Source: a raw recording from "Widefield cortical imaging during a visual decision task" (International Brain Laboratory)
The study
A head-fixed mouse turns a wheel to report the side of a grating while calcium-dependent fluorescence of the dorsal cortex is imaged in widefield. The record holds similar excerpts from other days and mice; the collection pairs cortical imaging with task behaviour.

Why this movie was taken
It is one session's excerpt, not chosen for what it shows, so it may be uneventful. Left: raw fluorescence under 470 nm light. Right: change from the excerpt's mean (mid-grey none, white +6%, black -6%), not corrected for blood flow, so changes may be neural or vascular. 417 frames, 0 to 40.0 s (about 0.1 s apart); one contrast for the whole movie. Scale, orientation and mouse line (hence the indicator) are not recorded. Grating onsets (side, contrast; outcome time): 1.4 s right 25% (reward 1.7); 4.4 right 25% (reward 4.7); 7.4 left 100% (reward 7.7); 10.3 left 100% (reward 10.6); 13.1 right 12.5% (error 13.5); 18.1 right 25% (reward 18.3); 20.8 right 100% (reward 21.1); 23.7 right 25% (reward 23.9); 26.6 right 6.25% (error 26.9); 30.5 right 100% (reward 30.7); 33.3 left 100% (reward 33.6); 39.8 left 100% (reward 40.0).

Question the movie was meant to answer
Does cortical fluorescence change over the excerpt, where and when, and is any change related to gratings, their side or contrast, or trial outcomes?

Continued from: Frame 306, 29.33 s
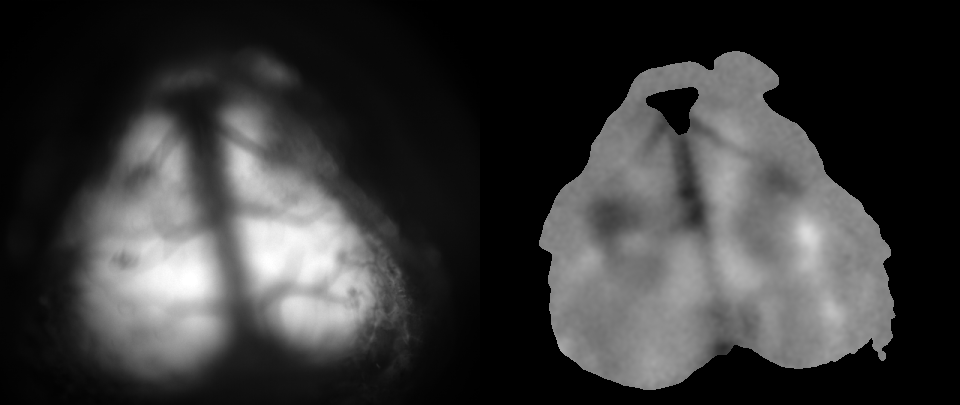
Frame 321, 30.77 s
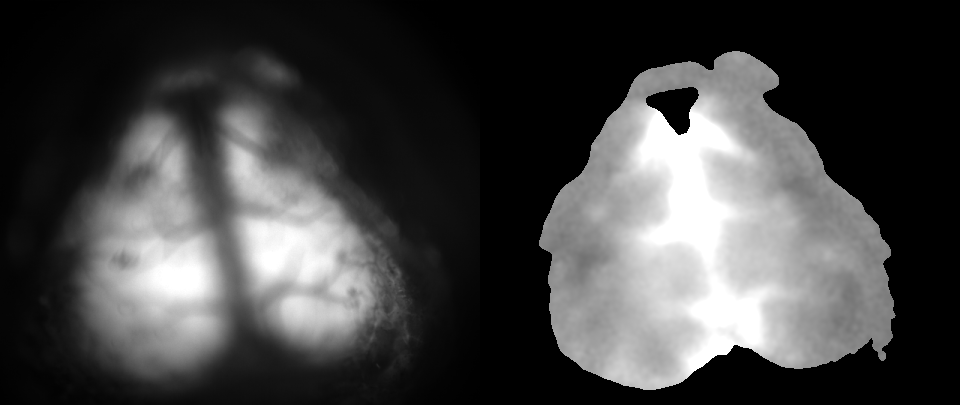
The mouse's cortex and large veins go through a full swing between trials, with neither grating nor answer. At 29.42 s the superior sagittal sinus and its tributaries jump above +6%, and frontal cortex rises too. At 29.81 s the sinus is back near its mean while lateral sensorimotor patches are near their peak in both hemispheres. The compact, presumed left patch outlasts its partner, still standing out at 30.00 s over a dark sinus, so it is probably calcium activity. A spontaneous movement could explain both signals, and reward is again unnecessary.

Cortex then dims broadly by 30.58 s, deepest in frontal and sensorimotor areas, as in earlier pre-grating dips. The right 100% grating is only 0.08 s old, too early to be the likely cause.

At 30.77 s, just after reward, the veins flip above +6% again. The presumed left posterior-lateral cortex, opposite the grating, is now about 3% brighter than its counterpart, where 0.2 s earlier the two were nearly equal. Side and delay match the previous right 100% trial, so a contralateral response is probably starting, although the venous swing partly covers it.

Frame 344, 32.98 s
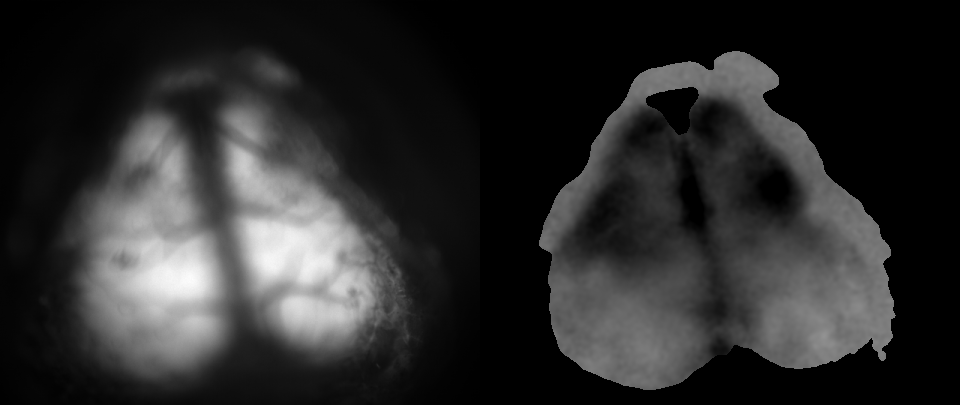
The presumed left visual cortex answers the right 100% grating, and much of the mouse's cortex fires with it. At 30.87–30.96 s, about 0.4 s after onset, left posterior-lateral spots reach about +6%, with the opposite side 3–4% lower, at the places that responded in the previous right 100% trial. Frontal, medial sensorimotor and parietal cortex saturate on both sides in the same samples, just after reward, so stimulus, turn and reward overlap; the one-sided part is best explained by vision. The left spots still stand out at 31.15 s.

The sinus stays saturated at 31.15 s, with compact lateral sensorimotor patches of about 5% on both sides, less focused than the left patch after the earlier right 100% reward, so grating and outcome alone do not set this response. The sinus falls unevenly and is dark by 31.92 s. At 32.21 s, medial sensorimotor and parietal patches rise in both hemispheres over the dark sinus, probably calcium activity with a small movement, as at 16.15 s. They fade by 32.60 s.

Frontal and sensorimotor cortex then darken steeply by 32.98 s, 0.3 s before the next grating. The darkest right spot lies where a frontal-lateral patch had been bright, so the same population probably falls quiet, though delayed blood inflow could deepen it.

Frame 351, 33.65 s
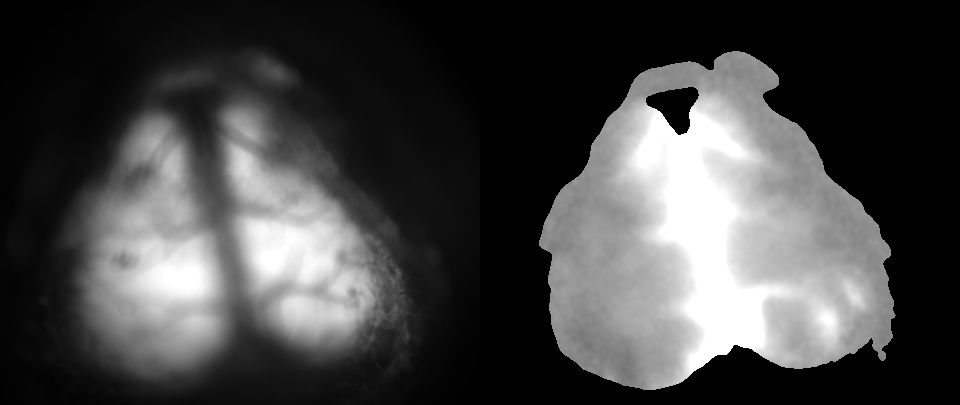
The presumed right visual cortex answers the left 100% grating. Two compact posterior-lateral spots appear there at 33.56 s, about 0.26 s after onset and just before reward, with no counterpart across the midline. They are at most barely detectable at 33.46 s, and the sinus is only modestly raised when they appear; they persist at 33.65 s. Side and delay match the first left 100% trial and mirror both right 100% trials, so a contralateral calcium response gains support. The two spots could be primary and higher visual areas; small vessels lie nearby, but they stay in register.

Paired sensorimotor dips deepen until 33.27 s, before the grating, then lift as medial frontal and parietal cortex brighten at 33.46 s, probably with the start of the turn. The lateral patches recover last, so these areas do not leave quiescence together.

The sinus and tributaries are rising by 33.56 s and saturate by 33.65 s. The rise starts before reward, which again favours movement-driven venous pressure.

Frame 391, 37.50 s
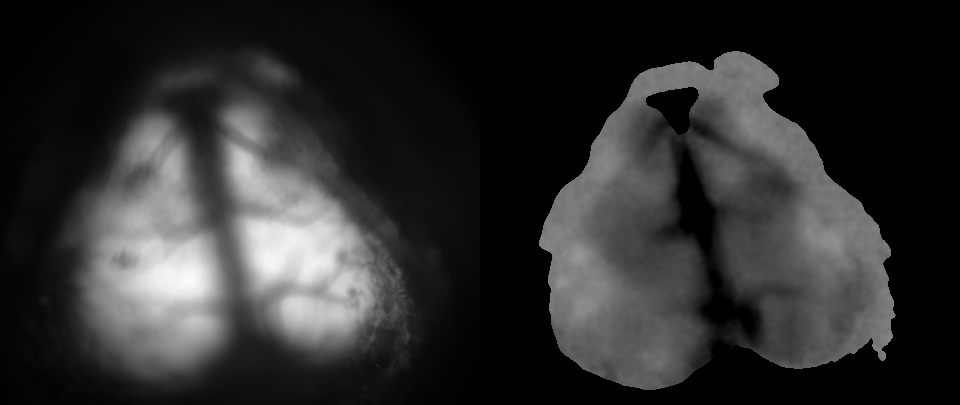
The mouse's large veins leave the bright state quickly, then darken gradually. The superior sagittal sinus stays near or above +6% until 34.71 s, over 1 s after reward, drops to about −3.5% by 35.00 s, and then sinks slowly to −6% by about 36.5 s, staying there at 37.50 s, with tributaries dimming too. The first drop is as abrupt as the earlier jumps; only the slow fall over the next 1.5 s fits gradual venous refilling.

Sensorimotor cortex rises on both sides by only 3–4% at 33.94–34.04 s, well short of the saturating burst of the first left 100% trial, and a small right frontal-lateral spot follows at 34.9–35.1 s, so grating side, contrast and reward do not set it. The right visual spots have faded by 34.33 s; posterior cortex then rises on both sides at 35.58 s, too late for a direct onset response.

Paired sensorimotor dips are deepest near 36 s and partly lift as the sinus darkens further, so the two signals separate. The next grating is still over 3.5 s away; my "pre-grating" label was therefore too specific. They more probably mark quiet after movement, perhaps with delayed blood inflow.

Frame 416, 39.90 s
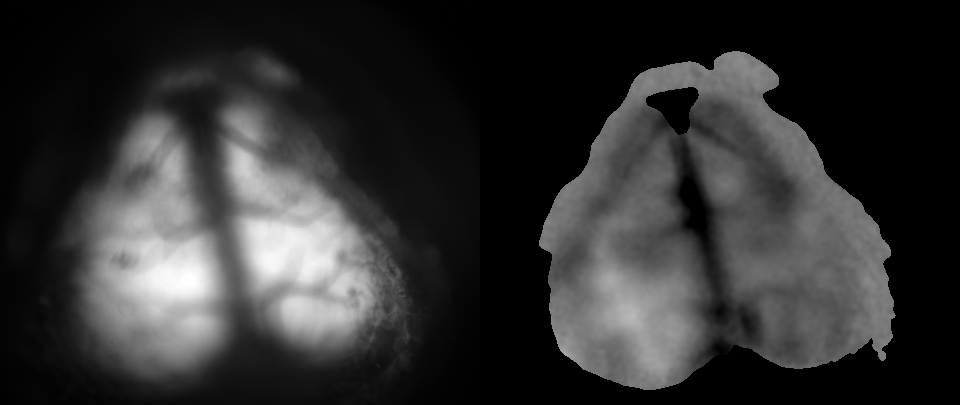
The mouse's paired sensorimotor areas fire a spontaneous burst about 1.5 s before the next grating. It is absent at 37.88 s, present in both hemispheres by 38.08 s, brightest at 38.27 s, most compactly in the presumed left, and reduced to faint medial patches by 38.65 s. The sinus lifts only briefly, from −6% to about −3% at 38.08 s, and is dark again while the burst peaks, so this is probably calcium activity around a small movement, needing neither grating nor outcome. The small venous lift at burst onset suggests that a weak movement moves the veins less than an answer does.

The presumed left posterior cortex, including visual areas, then rises by 39.13 s and remains patchily bright at 39.90 s, while the opposite side stays lower. This begins before the left 100% grating and lies on its own side, so ongoing activity explains it better. At 0.1 s after onset, it is too early to test the contralateral response seen at 0.2–0.4 s, which is supported by only a few trials against such spontaneous asymmetries.

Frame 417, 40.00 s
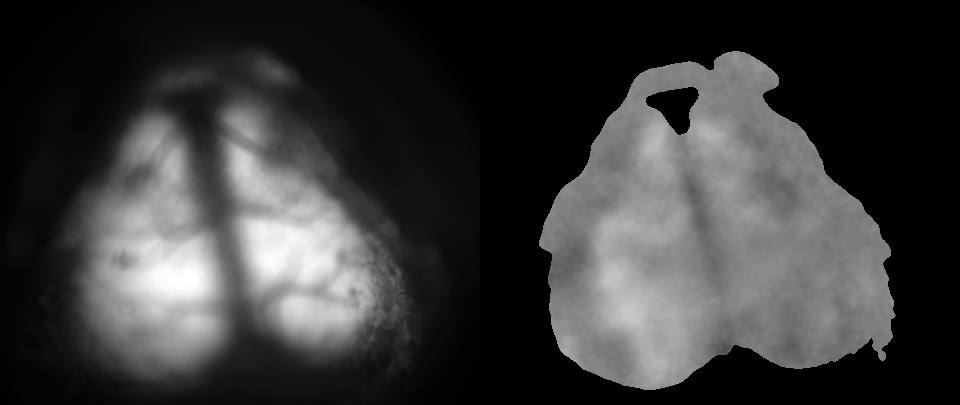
The mouse's large veins begin one last rapid flip as the left 100% grating is answered: within about 0.1 s the superior sagittal sinus goes from below −6% to only slightly below its mean, and its frontal tributaries lose most of their darkness. As before, this is too fast for blood flow recruited by local firing, so movement-driven venous pressure fits better. Medial frontal cortex rises slightly above its mean on both sides, perhaps partly turn-related calcium activity, while the lateral sensorimotor dips only partly lift on the presumed right.

The presumed right visual cortex shows no clear focal response about 0.2 s after onset, though it gains slightly more than the left. The left patches persist from before the grating, so they reflect ongoing activity. The excerpt ends here, and a slightly later response would be missed.

Across the excerpt, venous rises accompany all twelve answers and sensorimotor bursts accompany most, but both also occur between trials, whether rewarded or not. Contralateral visual responses are clear on four of the six 100% trials, twice for each side, and not clear at lower contrast.

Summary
Two processes share this signal: calcium entering active cortical neurons, and blood, which absorbs light. The superior sagittal sinus and its tributaries brightened with all twelve answers, 0.2–0.4 s after grating onset and sometimes within 0.1 s (13.46, 23.94 s). Raw sinus light swung from about 10% below to 30% above its mean, far beyond the display range. This is too fast for blood flow recruited by local firing. The sinus kept its place and width, so sideways brain shift is excluded; movement-driven venous pressure is likelier. Similar rises between trials (2.60, 19.33, 24.90, 29.42 s) needed no grating. Slow darkening from 35.0 to 36.5 s better fits venous refilling.

Sensorimotor patches often brightened after answers, strongest after the first left 100% reward (7.88–8.17 s). They also outlasted the venous flip after an error (27.12–27.40 s) and fired spontaneously (38.27 s), both over a dark sinus, so they are probably calcium activity around movement. In a similar wheel task, widespread bilateral activity precedes movement, which begins about 0.23 s after the stimulus (PMC8324299). The same areas dimmed before many gratings (7.12, 20.67, 32.98 s), but also near 36 s, over 3.5 s before one, so the dips probably mark quiet. Visual cortex usually brightened opposite a full-contrast grating.

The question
This movie answers it partly. Fluorescence clearly changes, mainly in large veins and in sensorimotor and frontal cortex. Venous rises accompany every answer, including both errors (13.46, 26.92 s), so reward is unnecessary; the sinus fell back within about 0.2 s after both errors and usually stayed bright longer after reward, but two errors cannot define an outcome effect.

Compact visual patches appear opposite the grating at 7.60, 21.06, 30.87 and 33.56 s, in four of six 100% trials, at mirror-symmetric places in the two hemispheres. The first was already faintly present before onset. The response was only faint at 10.67 s and not clear by 40.00 s, when the excerpt ended. In two other sessions of this mouse, right 100% gratings again light the left spots, and the right spots again favour left gratings. A contralateral response to full contrast is therefore well supported, and it fits the presumed orientation. None is clear at lower contrast: the left side gains 1–2% on the right in the right 25% trials, but similar leftward gains follow weak left gratings in the other sessions.

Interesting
1. The venous flips could report bracing or wheel turning through pressure. I am confident they are too fast for flow recruited by local firing and are not sideways shift, but unsure of the mechanism; up-and-down brain motion remains possible, and the task's onset tone, which sounds with the grating (PMC8137147), could contribute. Video, wheel traces and interleaved 405 nm or reflectance frames would separate these.

2. Sensorimotor bursts change sides: left-dominant at 21.54 s, right at 24.42 s, after two rewarded right gratings. Medial sensorimotor and parietal patches also rise together over a dark sinus (16.15, 32.21 s). Different limb, face or posture movements could recruit different networks. I am moderately sure of calcium activity, because activity-independent GFP fluorescence also rises at locomotion onset through blood changes (PMC12119086). Regressing corrected signals on tracked paw, whisker and tongue movements would test this.

3. Posterior cortex brightens on one side without a matching stimulus, on the right at 25.87 s and on the left from 39.13 s through 40.00 s. Such ongoing states might mask or alter visual responses. This is a weak guess from a few trials; comparing corrected pre-grating activity with evoked responses and choices over many trials, with pupil size as an arousal measure, would test it.

